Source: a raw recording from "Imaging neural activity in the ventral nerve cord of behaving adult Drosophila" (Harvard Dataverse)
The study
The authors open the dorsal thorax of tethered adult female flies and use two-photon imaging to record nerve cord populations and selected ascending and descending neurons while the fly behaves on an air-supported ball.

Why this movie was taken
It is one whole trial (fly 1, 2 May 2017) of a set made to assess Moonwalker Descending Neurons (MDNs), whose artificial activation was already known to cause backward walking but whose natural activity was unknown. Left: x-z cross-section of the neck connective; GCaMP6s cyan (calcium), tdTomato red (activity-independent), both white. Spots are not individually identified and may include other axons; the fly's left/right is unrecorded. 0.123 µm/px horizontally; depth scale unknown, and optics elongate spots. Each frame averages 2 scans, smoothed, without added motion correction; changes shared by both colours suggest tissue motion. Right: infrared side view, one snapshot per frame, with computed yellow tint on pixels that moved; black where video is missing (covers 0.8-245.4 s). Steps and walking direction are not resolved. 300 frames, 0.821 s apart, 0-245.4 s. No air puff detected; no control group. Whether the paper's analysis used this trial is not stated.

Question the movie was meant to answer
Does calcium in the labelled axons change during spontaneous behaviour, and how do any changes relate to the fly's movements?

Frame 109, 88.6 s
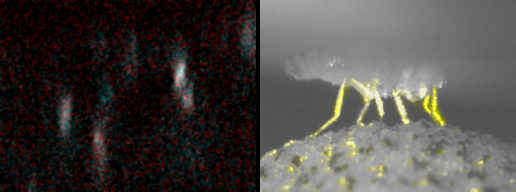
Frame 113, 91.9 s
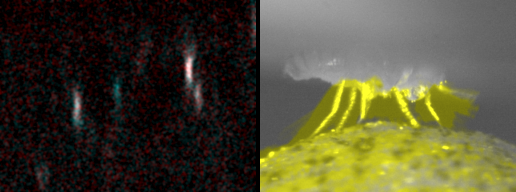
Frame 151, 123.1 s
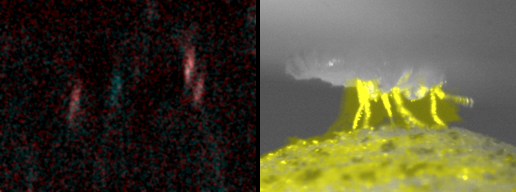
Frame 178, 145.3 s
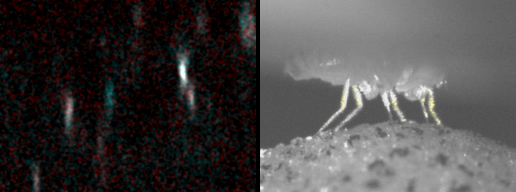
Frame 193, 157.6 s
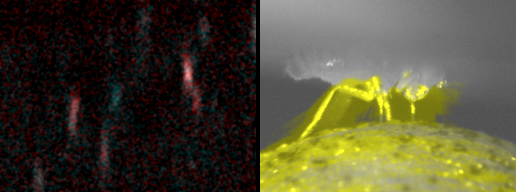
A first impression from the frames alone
Bilateral calcium bursts accompany some unprompted halts but not others. Seen: with no detected air puff, both sides shift strongly toward GCaMP6s around slowing or stopping (88.6, 95-97.7, 143.7-145.3, 162.5, 171.5 s; weaker near 218-221 s), while flies standing at 41.9, 69.8 and 196.2 s have tdTomato-dominated axons. Standing at 171.5 and 202.7 s looks alike in leg posture, yet calcium differs greatly. Known: artificial MDN activation drives backward walking. Inference: these axons may encode how the fly stopped (brief reversal, turn, aborted step) or a state, rather than standing or posture. The natural activity of these neurons is what the trial was meant to find, so a selective halt-related signal deserves testing.

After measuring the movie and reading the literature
Backward-walking fibres sometimes active in standing fly
In one tethered fly, nerve fibres labelled as backward-walking neurons showed high calcium on both sides in 7 of 14 standing bouts longer than four seconds, and low calcium in the other seven; no steady link to halting was shown.

Moonwalker descending neurons make a fly walk backwards when artificially driven. The first reader proposed that their natural calcium bursts mark some halts. In this movie that is not supported: 1 of 8 halts has a large burst, and the mean rise equals that at shifted times (p = 0.42). Across four movies 6 of 15 halts do, and one movie passes the shift test. Several named moments, including 95-97 s, are slow movement or turning.

The calcium changes themselves are sound. The two sides follow each other (r = 0.93), a neighbouring spot does not (r = 0.05), and standing changes green far more than red.

What remains is narrower. In fly 1, 7 of 14 stands longer than about four seconds have high calcium, and 7 do not. In 5 of 14 the signal climbed after movement ended, peaking 2.5-8.2 s later; two of these peaked at the end of the stand, perhaps in preparation for moving. Standing exceeds moving in all four movies but significantly in only two, both from fly 1. Fly 2 has no long stand, so nothing is claimed beyond one animal.

The clearest case starts near 157 s in trial 1310: both sides rise for about six seconds with the ball and legs still. A neighbouring spot brightened in both colours then, showing a tissue shift, but its ratio did not rise. Forward-backward ball rotation stayed within about one degree in the stands examined; the small creep was in the backward direction, also in a low-calcium stand. Slight leg pushing is therefore open. Tracked rolls just before three rises were forward or near zero, though a reversal within one frame could be missed.

Averaging two scans, smoothing and gamma cannot produce a rise in one colour on both sides; I undid the gamma, and saturation affects 0.03% of pixels, which could flatten peaks but not create them. Averaging and 0.82 s sampling could hide short reversals. Optical elongation could mix close axons, so spots may not be single MDNs. Cut-offs for the counts were chosen after seeing the data.

The nearest opened paper is the source itself (PMC6197219): it reports bilateral synchrony and events before brief backward walking, detected as rise onsets. I see a weak backward bias overall (rho = 0.22), but near zero in trials 1310 and 1300. Activity during motionless standing was not described in the passages read. Other work shows rest-active descending neurons and brakes that override MDN output. Cause and function are untested. The next test is full-rate treadmill data over all trials and flies.

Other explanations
1. Brief backward steps, as in the paper, plus indicator decay (about 35%; probably contributes to moving-phase bursts). For: slow tracked rotations, pooled rho = 0.22, n = 199, p = 0.002 (main 0.36, fly 2 0.60). Against: rho only 0.09 and 0.08 in 1310 and 1300; backward vs forward groups p = 0.08. Cannot explain calcium that climbs for seconds in stillness, unless movement was below detection. Reversals faster than one 0.82 s frame are not excluded.
2. Halt command or type of halt (about 10%): 1 of 8 halts in the main movie, 6 of 15 overall; many events occur during movement, most clearly in fly 2. The idea that prior speed, yaw or reversal sorts the halts was not testable with so few halts.
3. Turning: activity at high vs low yaw 0.86 vs 0.71 in main but 0.47 vs 0.72, 0.51 vs 0.87 and 1.09 vs 1.72 elsewhere: fails in 3 of 4.
4. Slow indicator decay only: median tau in stillness 28 s (main, 19 windows) and 16.5 s (1310, 29 windows); in movement medians 7.7, 4.7, 6.1, 8.8 s and fastest 2.3-3.9 s. Windows overlap and the fastest values are selected extremes, so this is supportive, not a test.
5. Tissue motion, focus: under 5% for the large bursts, though standing red is up 7-17% and a shift is visible at 157 s in 1310.
6. Leg push without displacement, or readiness before the next movement: open.

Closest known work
Nearest: PMC6197219 (opened): same data, same axons. Same: bilateral synchrony and activity tied to brief reversals. Left as new, if it holds: high or rising calcium in 7 and 5 of 14 long motionless stands of one fly.
PMC9605690 (opened passages): population recording of descending neurons; a very small fraction encode resting, so rest activity is a known kind; MDN not identified there.
PMC7710706 (opened passages): artificial MDN activation switches a resting or forward-walking fly to backward walking; natural activity when standing not described in passages read.
PMC11446846 (opened passages): BRK brake neurons suppress MDN-driven backward walking, so driven MDNs without stepping are possible.
PMC13001486 (opened passages): synchronous MDN firing is needed to start backward walking.
PMC6097840, PMC6135764 (abstracts only): larval MDN inhibits forward locomotion; DNp09 freezing neurons.

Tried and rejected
First trace script gave no output, rewritten. First ball grid too narrow in yaw, widened; unrelated-pair NCC maximum 0.47-0.55, cut set at 0.58. Fast walking is not trackable between snapshots, so direction is known only for slow frames. Rejected: general halt signal, turn signal, pure tissue motion. Could not run: full-rate treadmill alignment, more flies with long stands, silencing, spot identification. The >=1.5 and >=0.4 cut-offs for counting stands were chosen after seeing the values in a check. Literature: 7 searches, a limited negative.

